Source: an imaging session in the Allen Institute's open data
# A motor cortex that reacted to a spout it did not learn to move

In this session a mouse could earn water by activating one neuron in its motor cortex. The neuron did the opposite. Its calcium events fell to about a third of their resting rate, and most of its neighbours quietened too. The water spout kept stepping toward the mouse anyway, pushed mostly by flicker in the measurement and a slow creep of its own, and 24 of 98 trials ended in reward.

That failure created an unplanned experiment. Hundreds of spout movements arrived at moments the brain had largely not chosen, and the cortex responded to them. The most active structure, possibly a dendrite, paused for about half a second after a step. As the spout came within reach, the cell bodies brightened together, although they produced no extra bursts. The spout affected the cortex, through the senses or the movements it provoked, while the route from cortex to spout carried very little.

## The circuit and the task

Layer 2/3 of primary motor cortex is a recurrent network of excitatory pyramidal neurons and inhibitory interneurons. It receives input from sensory cortex and thalamus and feeds the deeper layers that send commands out of the cortex. A brain-computer interface tests how precisely this network can be retuned, by making reward depend on one arbitrary member, the conditioned neuron. In a published study of this task, the conditioned neuron roughly doubled its activity within 40 trials and moved the spout with brief bursts, while most other neurons changed little (2026 preprint, PMC12991118).

Here, 24 hand-picked cells were followed about 19 times a second, 125 µm below the surface, in a five-month-old male whose excitatory neurons made the calcium indicator GCaMP6s. Twenty-two had outlines the size of cell bodies. Two were much smaller and may be dendrites or slivers of cells. Changes in brightness are given as a percentage of each cell's baseline.

After a tone, the spout advanced in steps of about 0.7 mm, faster when the conditioned neuron's brightness exceeded a threshold. Nine steps within ten seconds brought it into reach. The task lasted 25 minutes and was preceded by about four minutes of rest.

One feature departs from the basic task. After every trial, rewarded or not, a blue light came on for about 2.4 seconds, and imaging was blind during it. The mouse also apparently received one minute of light pulses alone just before the task. It had been given two brain injections some weeks earlier, but the records do not say what was injected or what the light was meant to do. Its earlier training is also unrecorded.

## The conditioned neuron barely drove the spout

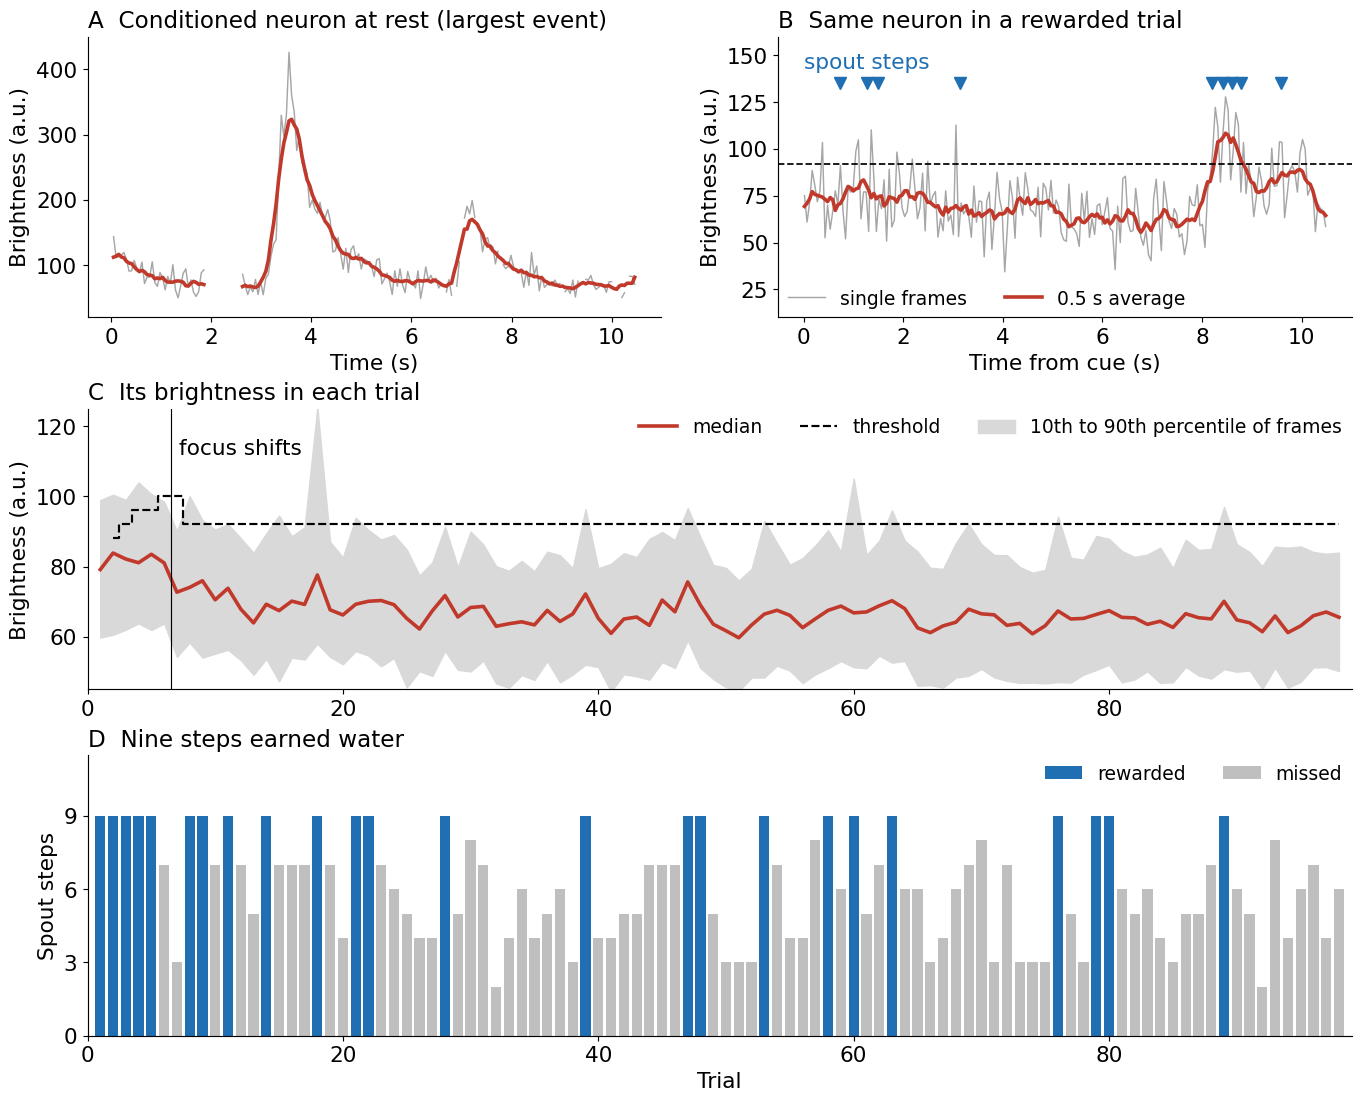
The conditioned neuron was capable of large signals. At rest it produced 3.7 calcium events a minute, an event being a rise of its own that stands well clear of the noise. The largest more than quadrupled its brightness (panel A). During the task it produced only 22 events, or 1.3 a minute, and their median height fell from 84% to 53%.

The spout was certainly connected to this neuron. The share of each trial that its signal spent above threshold predicted the rate of stepping closely (correlation 0.93). But the threshold sat only about two standard deviations of frame-to-frame noise above the neuron's usual level, so single noisy frames could cross it. Only 67 of 603 steps, or 11%, came during or just after an event. Panel B shows both kinds: four early steps set off by flicker, then a run of steps driven by a small burst. Sixteen of the 24 rewarded trials contained no detectable event at all.

The spout also crept forward unprompted. About one step in five followed no threshold crossing, coming early in a trial or after three to four seconds of standstill. Creep alone gave about three steps a trial, too few for water.

Performance did not improve. Once the threshold had been fixed, three successive blocks of 30 trials yielded 7, 7 and 4 rewards, while the neuron's baseline faded by 4%. The mouse remained eager, licking a median of 0.10 seconds after the spout arrived and collecting every reward. Real events did seem to help: 37% of those 90 trials were rewarded when they contained one, against 15% when they did not (p = 0.05). Events were also a little more common later, with 4, 12 and 6 in successive thirds of the task, but this brought no more water.

A probable obstacle is that reward said little about the neuron. A circuit can only strengthen the activity that earned water if that activity differs between success and failure, and here most successes came without a burst. Weak firing below the detection limit may have contributed to some of them.

## The opening run of successes was probably optical

The first five trials were all rewarded, which could pass for early mastery. Yet the conditioned neuron had no event in any of them. The imaging plane then lay about 2.6 µm from where it had been at rest, and the neuron's baseline was 19% brighter, close to the threshold (panel C).

After the sixth trial the plane returned and the baseline dropped by 12%. Other cell bodies changed at the same time, from 19% dimmer to 14% brighter, as expected when a thin optical section moves through cells at different depths. The experimenter was also raising the threshold during these trials, and the first miss came just before the plane moved. Focus and threshold together are enough to explain the apparent collapse in skill.

## Most cells became quieter when the task began

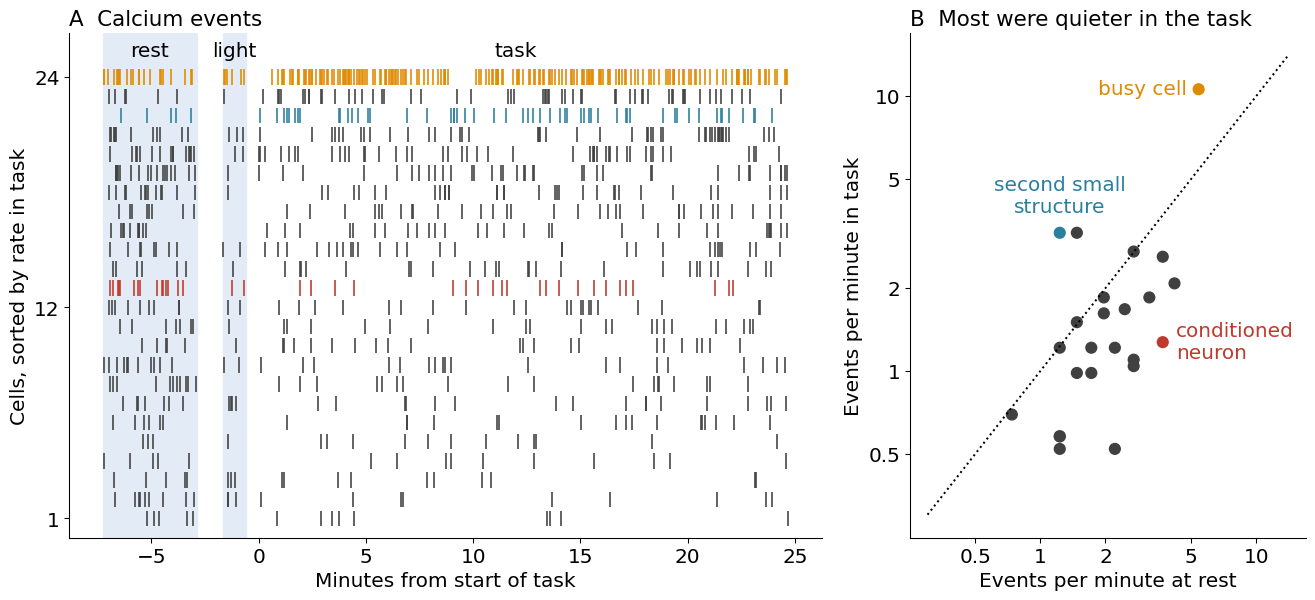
Activity was sparse. During the task the median cell was in an event less than 3% of the time. Events in cell bodies had a median height of 58% and lasted about 1.4 seconds. Their sizes were skewed, with the largest tenth carrying 37% of the summed signal. They are probably bursts of spikes: under typical population imaging conditions, often fewer than one in ten isolated spikes is detected in GCaMP6 transgenic mice (Huang and colleagues, 2021, PMC8060029). A quiet cell here may still have been firing single spikes.

Of the 22 cell bodies, 16 had a lower event rate in the task than at rest, five barely changed and one doubled its rate. Their average fell by about a third, from 2.1 to 1.4 a minute. The conditioned neuron's decline was therefore a strong case of a general change. Both small structures went the other way and roughly doubled their rates.

The drop did not build up gradually. The rate was already 1.3 a minute in the first third of the task and recovered slightly to 1.5 in the last, while baseline brightness faded by about 10%. Large events declined by a third as well. Allowing generously for dimming of the signal reduced the drop to about a quarter but did not remove it. During the light pulses alone the rate was 2.0 a minute, close to that at rest. That argues against immediate silencing by the light, though it rests on only 39 usable seconds and cannot exclude a delayed effect.

A change of state is the likeliest explanation. An alert mouse waiting for water may hold its superficial motor cortex under stronger inhibition, or stop making the idle movements that drove these cells. Selection could add to the effect, since cells picked for visible activity at rest need not be the ones a task recruits.

## Reward brightened every cell body without extra bursts

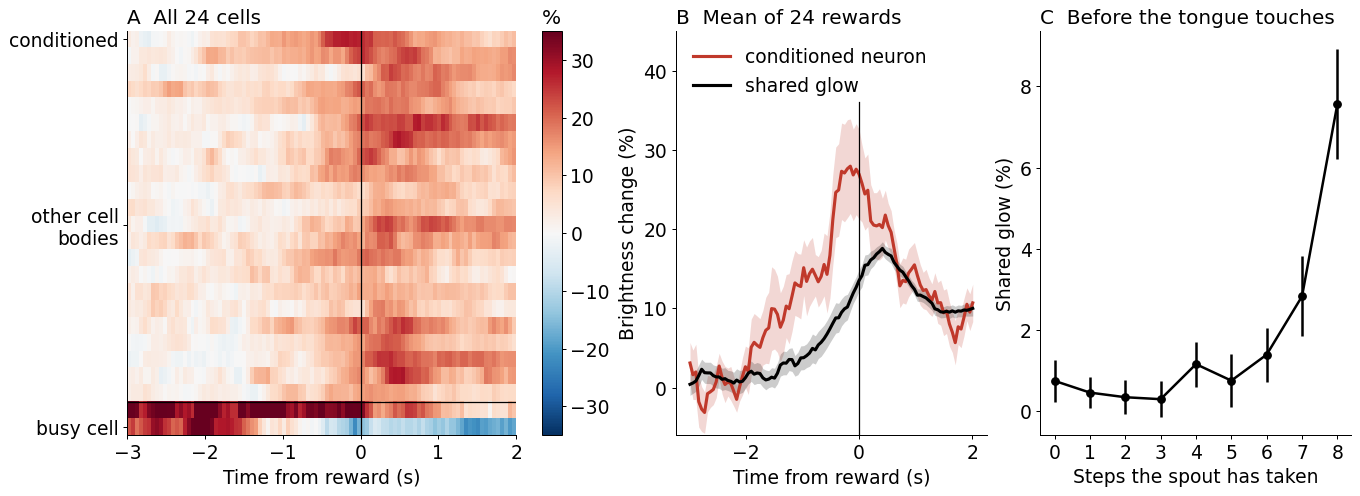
In the second after reward, all 22 cell bodies brightened, by 9% to 23%. Taken at face value, that would make every one of them a reward cell. But their events did not become more frequent: the unconditioned cell bodies started 1.1 a minute in the two seconds after reward, against 1.4 across the task. With all events left out, the median cell still brightened by 14%, compared with 17% when they were kept.

What rose was a smooth signal common to the cells, here called the shared glow. It averaged 15% in the second after reward and reached at least 7% after every one of the 24 rewards. Its probable source is the neuropil, the mesh of axons and dendrites around each cell body, whose fluorescence is known to leak into cell signals. It would then reflect incoming axons and the branches of many unrecorded neurons. A small, even rise in single spikes across all the cells cannot be excluded.

Brain movement explains at most part of it. Accounting for measured displacement removed about a third of the rise. However, the glow was still 14% at moments when the brain was within about a micrometre of its usual place, and a cell's sensitivity to focus did not predict its reward response (correlation −0.10). Water, licking and arousal came together, so the glow cannot be assigned to any one of them.

## The glow began as the spout came within reach

The glow did not wait for water. In the second before the spout arrived it already averaged 7%, and it was just as large in the 19 rewarded trials with no earlier lick contact. It stayed below 2% through the first six steps, reached about 3% after the seventh, and 8% after the eighth, one step short of reward (panel C). Elapsed time does not explain this, because late in a trial, with the spout still distant, the glow remained at baseline.

Cause could run in either direction, since a brighter patch also lifts the conditioned neuron toward threshold. Steps that were not immediately followed by another help to separate the two. Each of steps two to six was followed by a rise of only 0.7 percentage points. The seventh was followed by 1.9 points and the eighth by 5.4, though the last figure comes from just 12 steps. Movements of the same size had far more effect when they ended close to the mouth.

The mouse probably sensed the spout's nearness, perhaps with its whiskers, and began licking. Licks registered only on contact, and in 7 of the 28 trials that reached eight steps the tongue touched the spout before it had fully arrived. Because 24 of the 28 went on to reward, nearness, licking and expectation cannot be told apart.

This arrangement could form a loop in which an approaching spout brightens the neuropil and the neuropil pulls the spout closer. Over whole rewarded trials the glow supplied only about 13% of the conditioned neuron's above-threshold signal, but after the eighth step it supplied about a third. It may therefore have helped finish trials that were nearly won. The neuron's own rise came earlier (panel B). Its lead is not evidence of intention, since a rise in its signal, whether burst or noise, is what defined a rewarded trial.

## The busiest cell paused when the spout stepped

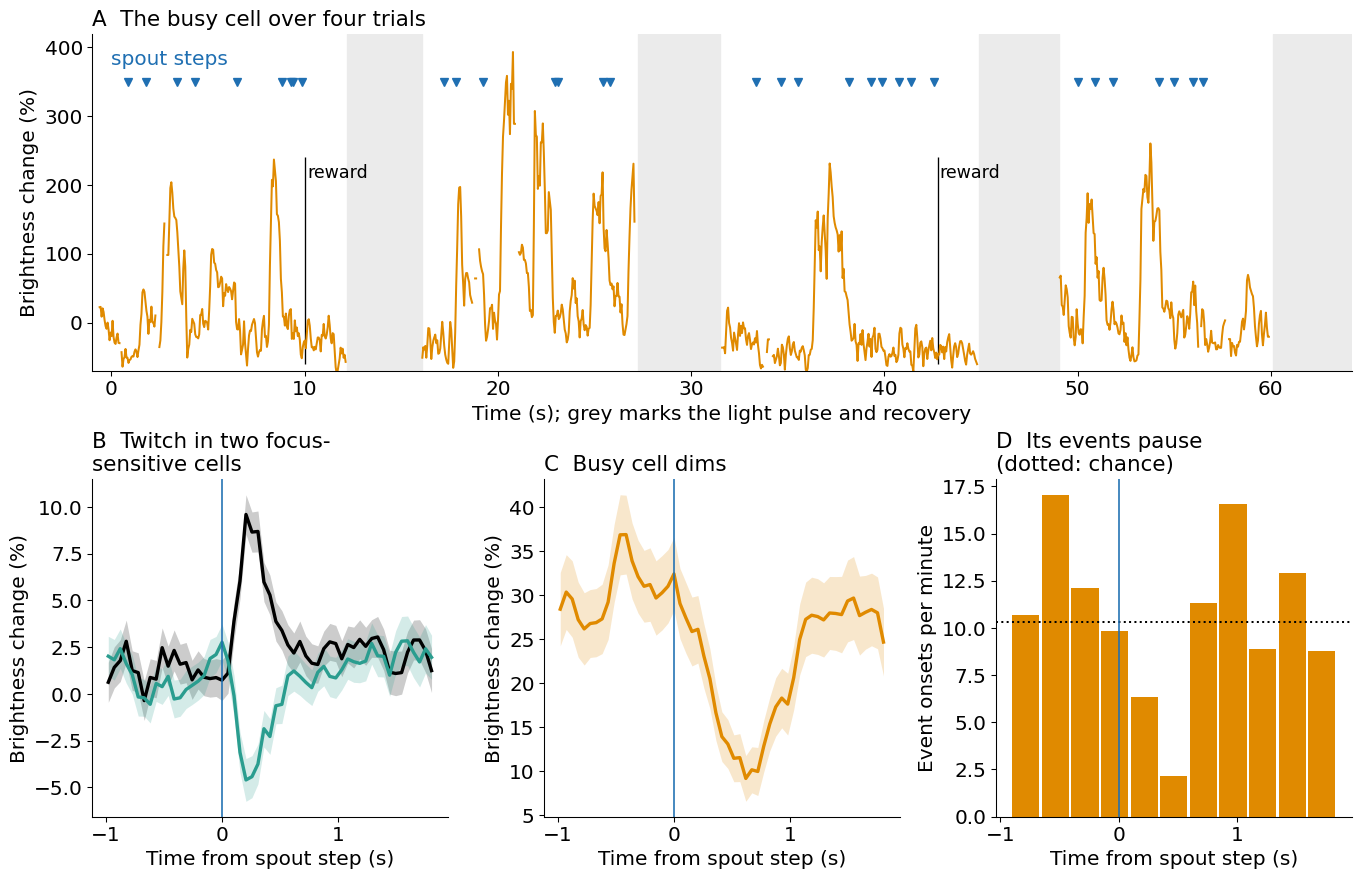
One of the two small structures, called the busy cell in the figures, produced 10.5 events a minute, nearly a quarter of all events in the task. They rose within about 0.2 seconds and fell halfway back in about 0.4 seconds. Whatever drove this cell was interrupted by the spout.

The cleanest test comes from 333 steps that were set off by flicker or creep while the spout was still far away. Between 0.1 and 0.6 seconds after these steps, the cell started events at 4.9 a minute, against 10.3 at matching times in other trials (p = 0.001). Its average brightness fell from 34% above baseline to 11%, was lowest at about 0.65 seconds, and recovered just after one second. Reward quietened it further. In the two seconds after each of the 24 rewards it started one event in total, where about eight were expected.

Steps also appear to have moved the brain. About 0.2 seconds after a step, some cells briefly brightened and others dimmed (panel B), in a pattern that resembled their changes during the early focus shift (correlation 0.72) at about a quarter of the size. The mouse probably twitched. Without that comparison these deflections would look like fast sensory excitation and inhibition.

The twitch is unlikely to explain the busy cell's pause. It was over by about 0.4 seconds, before the cell reached its lowest point. The cell also dimmed by 19 percentage points after the half of the steps with the least twitch, compared with 27 after the rest. Two other cells had responses that outlasted the twitch, both upward: one cell body by 4%, and the second small structure, which was very sensitive to movement, by 11%.

Sensory cortex and thalamus are known to excite both pyramidal neurons and parvalbumin interneurons in the whisker region of motor cortex, so that incoming signals bring local inhibition with them (Goz and Hooks, 2023, PMC10167893). The sound or touch of a step could pause the busy cell through such a circuit. Alternatively, the cell may accompany some ongoing movement that the mouse interrupts whenever the spout moves. Both are guesses, as no interneurons were recorded and body movements were not measured here.

## Step responses lasted, but trials left little trace

The responses to the spout persisted across the session. The busy cell's dip was 31 percentage points in the first half and 15 in the second, so it weakened without disappearing. The step-excited cell body rose by about 4% in both halves.

Preferences for a moment in the trial were much harder to find. On missed trials, only two to four of the 24 cells, depending on the measure, repeated their time course after the tone from one half of the session to the other, little more than chance would give. With so few events per cell, weak preferences could have been missed. A cell body with an event in one trial had one in the next 26% of the time, against 24% by chance. There was one striking exception, a cell that packed 13 of its 45 events into 80 seconds late in the session and then subsided.

Once the threshold was fixed, a reward did not make another more likely. The next trial succeeded 21% of the time after a reward and 20% after a miss. The conditioned neuron began it about 3% brighter after a reward but was no more active over the trial as a whole. Other signals also hinted at carry-over in the first two seconds, with the glow at 2.1% after a reward against 0.6% after a miss, and the busy cell at 49% against 14%. Neither difference was reliable (p = 0.10 and 0.07). If real, they probably reflect arousal that outlasted the drink.

## What this session suggests

In this one mouse, the ingredients usually thought necessary for learning were partly in place. The animal wanted the water, a few cells in its motor cortex responded to single steps of the spout, and reward was accompanied by a signal seen in every recorded cell body. What was missing was frequent activity in the one neuron that mattered, and a dependable link between that activity and reward.

My best guess is that a neuron that was lively at rest became too quiet in the task to be discovered, while chance rewards obscured the few bursts it did contribute. The blue light is a serious alternative. It began about 2.3 seconds after each reward and could have interfered with plasticity, but there were no trials without it. The session shows that learning failed and what the circuit did meanwhile. It cannot establish why learning failed.

